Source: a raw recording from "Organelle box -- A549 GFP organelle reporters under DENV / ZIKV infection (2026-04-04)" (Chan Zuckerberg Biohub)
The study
Live A549 human lung adenocarcinoma cells, each well carrying one GFP-tagged organelle marker (seven in all), were imaged in 3D every 6 h on a spinning-disk confocal, either uninfected or infected with Dengue or Zika virus.

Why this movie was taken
It is one of nine fields from the PEX3 well given Zika virus (D6); Dengue (D5) and uninfected (D4) wells have nine fields each. The collection allows organelles to be compared across conditions; this field was not chosen for what it shows. Left: GFP-PEX3, marking peroxisomes, as a maximum projection that may not span the cells' whole depth (gamma 0.7, fixed contrast; brightest parts can saturate). Right: label-free phase of the same field, one plane, reconstructed from brightfield. Five frames, at 0, 6, 12, 18 and 24 h after the first; filming began a few hours after virus was added, dose not given. Scale 0.352 µm per pixel. No channel reports which cells are infected. Cells can move, divide or detach unseen between frames; bleaching, drift and focus are uncorrected. Each condition is one well, and its fields may overlap, so they are not independent replicates.

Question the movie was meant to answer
Do the abundance, brightness or distribution of peroxisomes, or the cells' number and shape, change over 24 h in a Zika-exposed well, and if so, how does this compare with the other wells?

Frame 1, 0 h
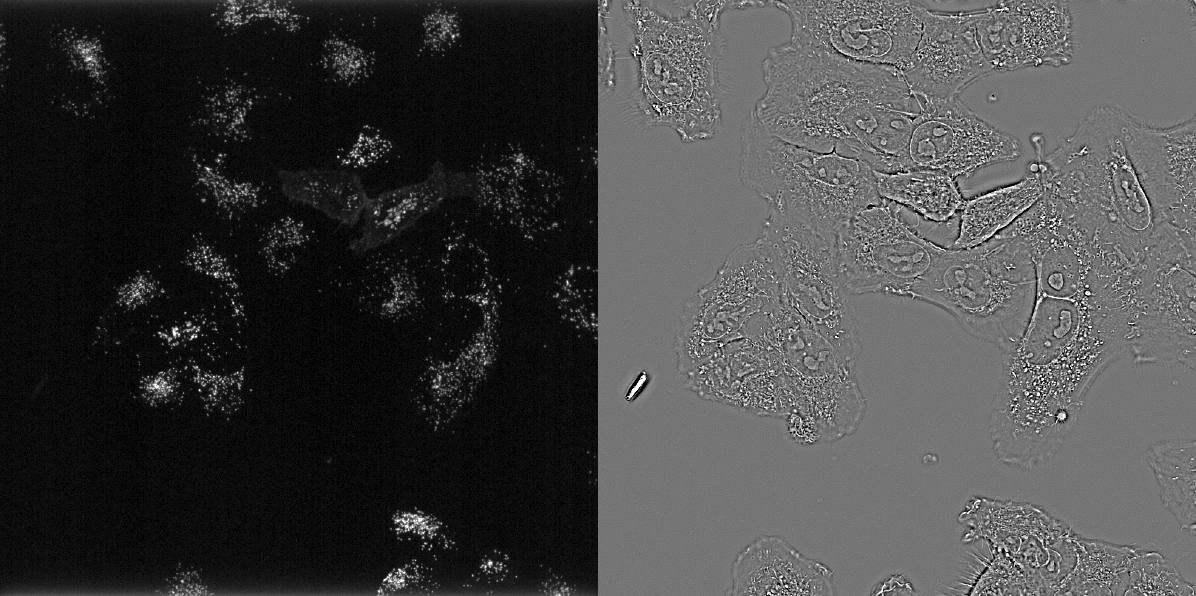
These A549 lung epithelial cells carry GFP on PEX3, a peroxisomal membrane protein that docks PEX19 as it delivers newly made membrane proteins. Peroxisomes break down very-long-chain fatty acids and hydrogen peroxide, help make ether lipids, and carry some of the antiviral adaptor MAVS. Their number reflects growth and division balanced against pexophagy, and microtubules help position them. In other studies, flavivirus infection or capsid alone reduced peroxisomes, and capsid binding to PEX19 was proposed as the cause, blunting interferon induction; but a Zika capsid mutant that cannot bind PEX19 still reduced them in A549 cells (PMC8874546), so the mechanism is disputed. This well asks whether Zika exposure brings a similar change here.

A few hours after virus addition, the peroxisome population looks intact: nearly every cell holds many separate puncta, mostly clustered around or beside the nucleus and thinning toward the edge. Some cells pack them into bright, compact groups and others scatter them, probably reflecting differences in cell shape and reporter level. The cells form flat, well-spread islands with thin margins, clear nuclei and prominent nucleoli, and show no widespread rounding. Two narrow, sharply bordered cells in the central island also carry diffuse GFP signal, perhaps from excess PEX3 outside peroxisomes or from greater cell thickness. Infection cannot be assigned to any cell, so this is an early reference rather than a pre-infection baseline.

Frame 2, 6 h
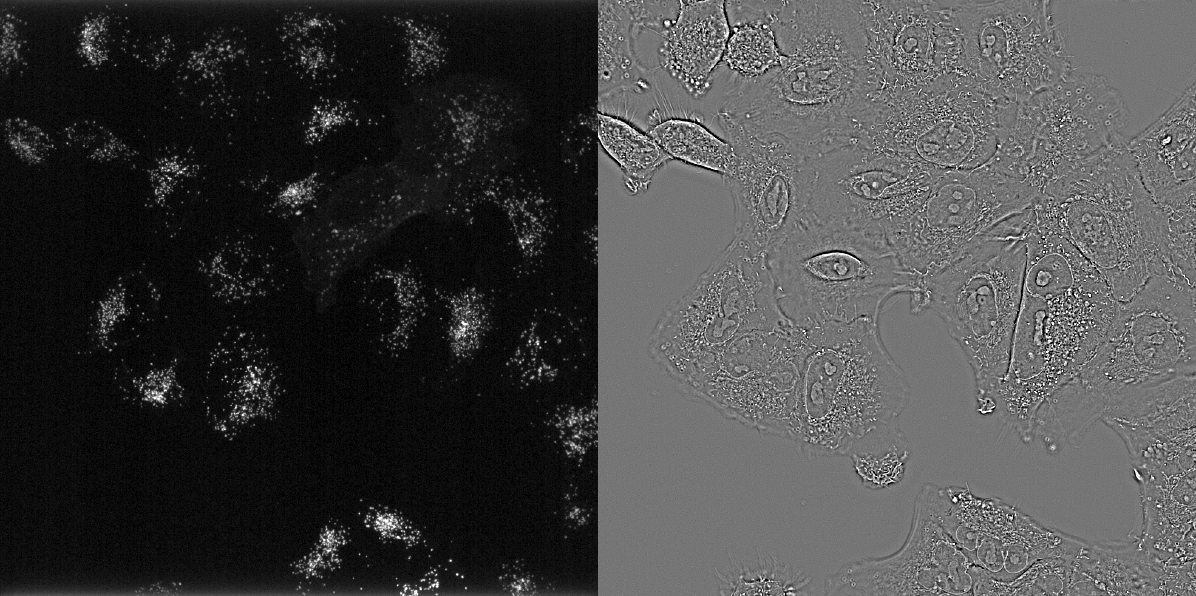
Peroxisomes persist while the epithelial islands move and spread: nearly every cell still holds many separate PEX3 puncta, so there is no field-wide loss by 6 h. Their arrangement still varies. Several cells cluster them tightly beside the nucleus, and in the vacuole-rich cell on the right of the central island, a long arc has gathered into a compact group. It is probably the same cell, since its crowded vacuoles and neighbouring border were already there at 0 h. Microtubule-based positioning and shape change could explain this without infection.

The two narrow cells with diffuse GFP have probably become the broad, flat, fainter pair spanning the island, closing the gap beside them. Dimming with spreading favours cell thickness as part of the diffuse signal, though bleaching or falling reporter level could contribute. They may be sisters re-spreading after division, but no mitosis was captured.

More cells occupy the field, with compact, sharply bordered ones at its upper left; migration, division or field drift could contribute. A granular knob at the lower edge of the island to the left, with almost no PEX3 signal, was already present at 0 h and is now larger. It is probably a ruffling or retracting piece of cell margin, where few peroxisomes reach, though a cell fragment is possible. Widespread cytopathic rounding remains absent.

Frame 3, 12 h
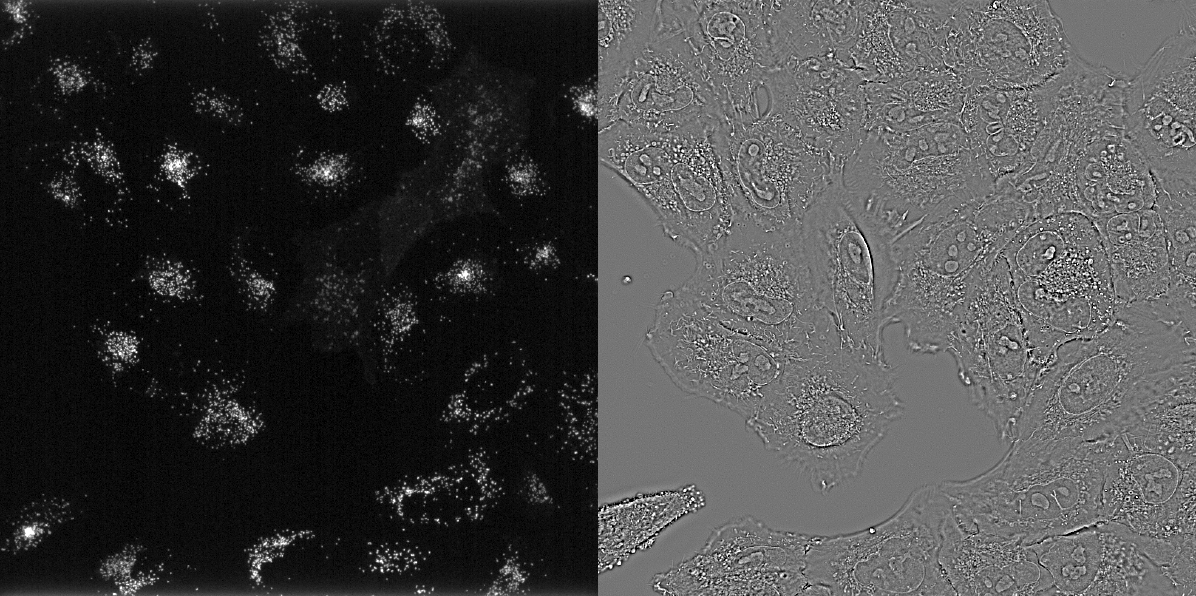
The cells are still spreading and closing ranks, and their peroxisomes remain abundant, so 12 h brings no field-wide PEX3 loss. The central and lower islands advance into the gap between them, while the upper-left region, where compact cells stood at 6 h, is now a flatter sheet, consistent with re-spreading. The granular knob below the central island is gone, withdrawn or detached, and a flat margin lies there instead.

Peroxisomes crowd more tightly in some cells: the densest patches now hold about 39% of the PEX3 signal, up from about 29% at 6 h. The brightest foci lie beside nuclei, as in the vacuole-rich cell, whereas spread cells near the lower right have puncta ringing clear nuclei. Dynein-biased transport toward the centrosome could produce the former, and spreading the latter; viral remodelling is possible but unassigned.

The diffuse-GFP pair keeps its haze and relatively dim puncta, whereas equally flat neighbours lack haze. Thickness alone, which I favoured earlier, is therefore insufficient; these cells probably hold more PEX3 outside peroxisomes. A granular, sharply bordered elongated cell with one very bright, compact PEX3 focus appears at lower left, probably having migrated in, but widespread rounding is still absent.

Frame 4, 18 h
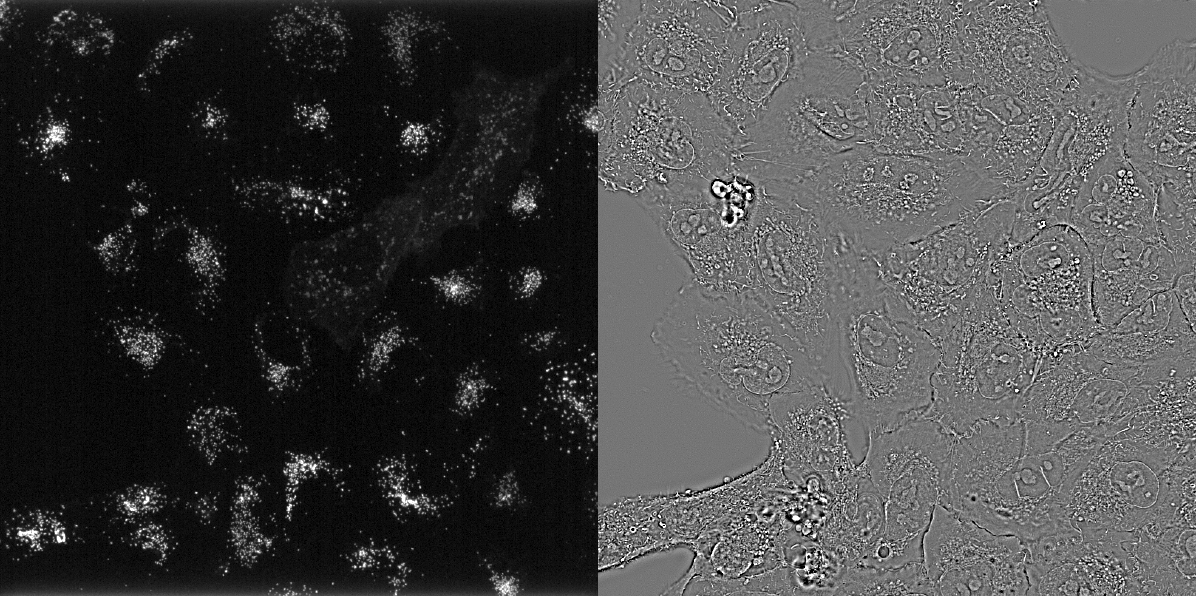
The epithelial islands have joined: central and lower cells now meet across most of the gap between them, and the granular cell at lower left has probably elongated into a bridge to the lower island. This looks like active migration and spreading.

Peroxisomes remain abundant, so PEX3 still shows no field-wide loss at 18 h. One broad cell left of the diffuse-GFP pair, probably the one with a compact cluster at 12 h, now spreads its signal and includes several enlarged, bright puncta; the lower-left cell also contains bright, chunky bodies. Clustered or swollen peroxisomes, or autolysosomes taking up GFP, could explain these. The pair keeps its haze and dim peroxisomes.

Three blebbed, refractile bodies have appeared, one near the upper-left margin and two in the lower island, with little associated PEX3. They are probably dying cells or fragments, suggesting local death while most neighbours stay flat. Zika cytotoxicity or ordinary turnover is possible; comparison with the uninfected well is needed.

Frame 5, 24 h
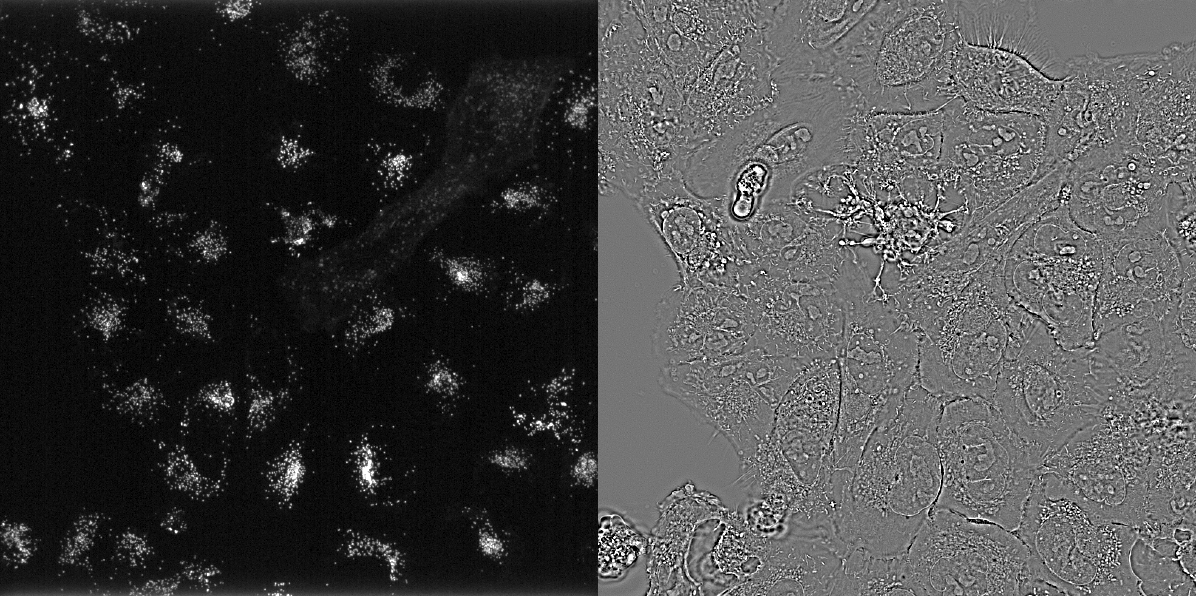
Spreading has nearly stopped, and death or collapse becomes the clearest change. A shrunken, granular body with branched processes sits beside the diffuse-GFP pair, probably the broad cell with enlarged puncta at 18 h. The processes look like retraction fibres, left when a cell contracts while its adhesions hold. Its PEX3 signal is compacted into bright patches, so it probably kept peroxisomal membrane as it contracted. Those large puncta may have been an early sign of stress, though one cell cannot show this.

Near the left margin, a smooth, two-lobed refractile body lies against a shrivelled-looking strip, with PEX3 puncta over both; it is probably another dying cell, perhaps linked to the blebbed body seen nearby at 18 h. The lower-left bridge is gone, leaving granular, rounded bodies nearby, so the cell has retracted, moved or died. A granular cell at the right edge holds coarse, clumped puncta but has not collapsed. Zika cytotoxicity or ordinary turnover could explain these scattered cells.

Most neighbours stay flat, with abundant peroxisomes, often clustered against the nucleus with arcs curving partly around it. The puncta detected are no longer increasing, about 1,800 at both 18 and 24 h. The pair narrows yet keeps its haze, but its puncta are now fainter. Over 24 h this field shows rearrangement without general PEX3 loss; attributing any change to Zika requires the uninfected and Dengue wells plus an infection marker.

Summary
Peroxisomes handle lipids and peroxide and carry some of the antiviral adaptor MAVS. PEX3 sits in their membrane, so GFP-PEX3 shows where that membrane is, not whether its enzymes or MAVS work. At 0 h, A549 islands held many separate peroxisomes per cell, mostly beside the nucleus. From 6 to 18 h the cells spread and the islands met across most of the gap between them, probably through migration and division, while peroxisomes stayed abundant. Their arrangement varied between cells, from rings and scattered puncta to tight juxtanuclear clusters, which grew brighter from 12 h. A pair of cells with diffuse GFP flattened by 6 h and kept its haze, so these cells probably hold PEX3 outside peroxisomes. By 18 h one broad cell had enlarged puncta and three blebbed bodies had appeared. By 24 h spreading had nearly stopped: probably that same broad cell had collapsed, leaving branched processes and compacted PEX3, a two-lobed refractile body lay near the left margin, and rounded bodies lay where the lower-left bridge had been. Most neighbours remained flat.

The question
The movie answers partly. Peroxisomes are not lost across this field: detected puncta rise from about 1,230 to 1,800 and peroxisome clusters, a rough proxy for cells, from about 25 to 41, with no steady dimming. The densest patches hold 28% of the PEX3 signal at 0 h and 41% at 24 h. Most cells stay flat; probable death is scattered at 18 and 24 h.

Compared with a few fields of the other wells, cell growth is similar but puncta rise less. In two uninfected fields puncta roughly double and puncta per cluster hold or rise (53 to 53, 44 to 51). They slip here (49 to 44), in two other Zika fields (46 to 41, 50 to 32) and in one Dengue field (51 to 47). This fits a modest fall in peroxisomes per cell, but crowded puncta merge, clusters can split, and starting density differs. Tighter packing does not recur in both other Zika fields. Granular, blebbed or collapsed cells are common at 24 h in the Zika fields and rarer in the uninfected ones, where rounded cells are mostly smooth. That suggests a Zika effect; in other work, Zika-infected A549 layers begin to round near 24 h (PMC9431523). With one well per condition and no infection marker, it remains a suggestion.

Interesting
1. The diffuse-GFP pair has faint puncta by 24 h, although one cell of the likely 0 h pair had bright ones. Excess PEX3 may be mislocalised; in other work, high PEX3 triggers peroxisome clustering and pexophagy (PMC11166455). A fainter hazy patch in an uninfected field suggests that Zika is not needed. The haze is clear, but the cause and the 0–6 h identity are uncertain. Stain PMP70 and catalase, and block autophagy.

2. Enlarged puncta preceded probable collapse of the same cell. Swelling, clustering or lysosomal uptake could accompany stress. Another Zika field at 24 h also has coarse PEX3 clumps in granular cells and a body with branched processes, so the pattern recurs, though the order was followed in only one cell. A right-edge cell here has coarse puncta but has not collapsed. Image every few minutes with LAMP1, a caspase reporter and viral-antigen staining.

3. The vacuole-rich cell keeps a compact peroxisome cluster from 6 to 24 h, lying among its vacuoles. Vacuoles may crowd peroxisomes, or dynein may gather them. Zika causes vacuoles in neural progenitors (PMC9555206), but here they were prominent at 0 h, and an uninfected cell at 24 h also packs granules and peroxisomes beside its nucleus. Persistence is fairly clear, cause unknown. Stain ER, lysosomes, lipid droplets and NS3, then perturb microtubules, in infected and uninfected cells.

